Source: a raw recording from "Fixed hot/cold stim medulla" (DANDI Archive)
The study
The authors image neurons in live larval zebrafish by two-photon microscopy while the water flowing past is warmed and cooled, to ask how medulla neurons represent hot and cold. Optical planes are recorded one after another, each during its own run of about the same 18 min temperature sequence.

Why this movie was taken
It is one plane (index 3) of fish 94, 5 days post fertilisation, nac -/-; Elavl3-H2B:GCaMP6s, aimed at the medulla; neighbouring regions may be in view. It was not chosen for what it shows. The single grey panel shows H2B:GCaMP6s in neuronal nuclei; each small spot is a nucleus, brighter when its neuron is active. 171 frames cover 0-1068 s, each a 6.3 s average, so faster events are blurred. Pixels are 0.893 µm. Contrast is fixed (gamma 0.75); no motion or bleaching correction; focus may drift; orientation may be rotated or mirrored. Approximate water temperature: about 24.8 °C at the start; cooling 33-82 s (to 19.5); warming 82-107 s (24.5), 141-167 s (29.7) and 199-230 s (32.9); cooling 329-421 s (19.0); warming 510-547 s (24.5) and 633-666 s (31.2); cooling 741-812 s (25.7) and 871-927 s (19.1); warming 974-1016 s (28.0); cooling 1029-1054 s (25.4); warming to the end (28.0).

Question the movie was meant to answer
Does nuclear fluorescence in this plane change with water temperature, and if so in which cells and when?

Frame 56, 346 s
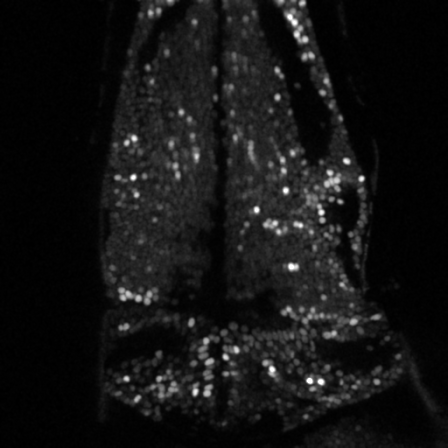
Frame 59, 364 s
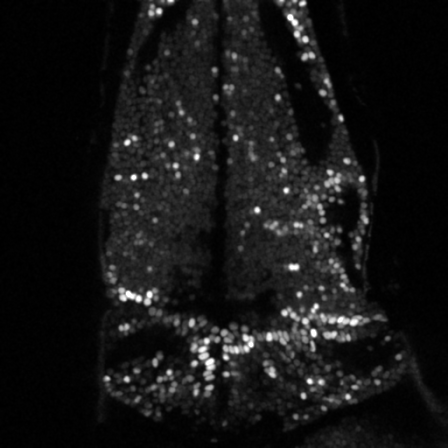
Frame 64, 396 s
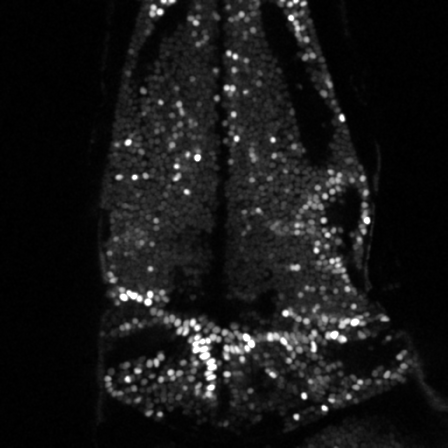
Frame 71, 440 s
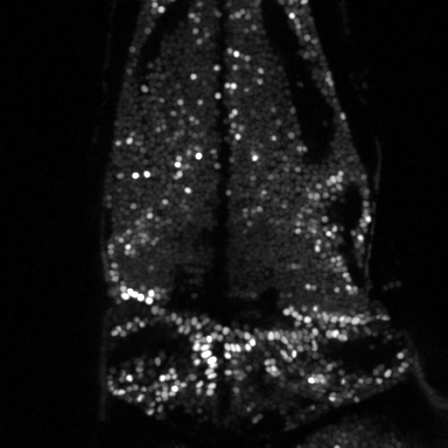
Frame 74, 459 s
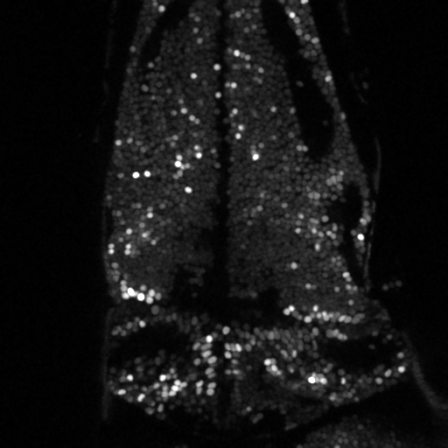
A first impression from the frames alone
A compact group whose cooling response depends on the preceding heat. Seen: the group climbs slowly in steady heat before cooling (from about 289 s and about 710 s). It becomes very bright as the water cools from the hot holds (364-440 s, weaker at 760-817 s), fades at steady 19 °C by 515 s, and responds only weakly to coolings that start near 25 °C (57-88 s and 911-942 s). Neither temperature level nor cooling rate alone explains an early climb in heat plus strong cooling responses only after heat. Inference: it may integrate heat exposure, report relief from heat, or follow a slow arousal or motor state. The notes report the same pattern in a neighbouring plane.

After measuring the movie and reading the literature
Cooling cells fire harder after heat, one fish
In one larval zebrafish, a strip of neurons at the edge of the hindbrain brightened about twice as much when water cooled from hot as when it cooled from mild (7 of 7 cells, and 7 of 9 in the next plane), but a second fish did not show this and each cooling was given only once.

Three things weigh against the claim from the start. A second fish did not repeat it (2/7 and 6/12 position-matched nuclei). Each cooling was given once, in fixed order. No test here can separate the duration of heat from its order in the run.

Within fish 94 the described pattern is seen. A strip of nuclei beside the border between medulla and cerebellum is dark at 25 °C and early in the 31 °C hold, brightens about fifteenfold over baseline in the long fall from 31 to 19 °C, and responds to later coolings in an order opposite to how cold or how fast they are. All 7 traced nuclei respond more to the fall from 31.4 to 25.7 °C than to the similar, faster fall from 24.5 to 19.1 °C; in the next plane 7 of 9 do, though that interval includes zero. The claim covers these nuclei only. The row opposite shares it in 11/15 and 15/31, and the medial band opposes it in the main plane but not in plane 4.

Raw processing could contribute. The movie is uncorrected for motion, averages 6.3 s, has a fixed display ceiling and is one optical section. Clipping affects only cooling 2. Averaging cannot create a twofold difference lasting tens of seconds. A change of focus could: the focal pattern agrees only moderately between the two coolings. In the 15 best-matched frame pairs the order holds 15/15 in both planes, but these are correlated frames that may favour the early part of cooling 4. Overall brightness runs the other way.

With each event held out, cooling rate times a slow heat trace predicts best (R2 0.75 and 0.47), against 0.30 and 0.09 for cooling rate times current temperature. That supports memory over starting temperature, but the memory model had more settings to choose from and predicts no first-cooling response, where one is seen. So it is incomplete.

The first reading's 'steady heat' was partly a slow fall, and the second climb precedes an approximate cooling knot by at most about 20 s. Integration of heat is not needed to explain these climbs. The burst at 244 s coincides with the most frame jitter and may be movement-linked.

I infer that cooling responses of these nuclei were larger after heat in this fish. Mechanism, relief and behaviour are untested. The record does not report this; the nearest paper opened, on mouse parabrachial cold cells (PMC13742151), does not, in the passages read, vary preceding heat. Shuffled matched coolings with a structural channel and tail recording would decide it.

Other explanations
(a) Cooling gain set by current temperature, no memory (20%). For: it also predicts cooling 3 above cooling 4 (3.20/2.41 main, 1.79/1.36 plane 4); early climbs occur in slowly falling or nearly falling hot water. Against: held-out fit is lower (0.30, 0.09), and the falls from 29.7 and 28 °C give little response; both falls are small.

(b) Heat aftereffect or offset not needing cooling rate (10%). For: predicts the right order. Against: lower held-out fit.

(c) Habituation or fixed order (10%). Against: cooling 1 is weak although nothing precedes it, but cooling 1 is not focus-matched; the medial band prefers cooling 4 in the main plane but not in plane 4.

(d) Focus drift (10%). For: image shift and local pattern follow temperature. Against: order holds in focus-matched pairs and the next plane.

(e) Arousal or swimming (5%). No tail record. Group signal is weakly negative with frame jitter (-0.26, -0.15) and blur (-0.26, -0.28), which are poor proxies for swimming; but jitter is highest in the 236-255 s burst (0.58, 0.72), so that burst may be movement-linked.

(f) Cooling rate, cold level, or adapting baseline alone: predict cooling 4 above cooling 3 in both planes; disfavoured.

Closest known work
Nearest opened: PMC13742151 (passages): cold-responsive neurons of the mouse lateral parabrachial nucleus, unresponsive to heat, that mediate cold-induced pain relief. Same: rostral hindbrain cooling-responsive population. Differs: mouse, noxious heat and 4 °C water; the passages read show no test of cooling after graded heat. Left as possibly new: dependence of a zebrafish hindbrain cooling response on preceding or starting heat.

PMC13171105 (passages): mouse cold-selective lamina I neurons; only a methods note on adapted Trpm8 afferents was relevant.

Not opened, abstract openings only: PMC8374708 (lamina I thermal encoding); PMC10624821 (Drosophila thermosensory ON responses independent of absolute temperature).

From memory, untested: Haesemeyer and colleagues on heat circuits in larval zebrafish hindbrain, and work on preoptic area and dorsal habenula in thermal homeostatic navigation. Searches did not return them, so novelty is weakly established.

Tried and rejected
Cooling 1 was set aside as evidence because of poor focus match. Nucleus-centred traces were supplemented by a locally registered whole-box measure. Sharpness and jitter were tested as movement proxies and are only weakly informative; an earlier impression that the group is brightest in the sharpest frames was dropped, since sharpness is similar in heat and cooling 2. A whole-field preference map shows mixed signs everywhere (main median -0.20, plane 4 -0.05), so the preference is local, not field-wide, but not unique to the group. One frame near 427 s in fish 62 brightens globally; it lies in cooling 2, outside the cooling 3 and 4 windows used for that fish's index.

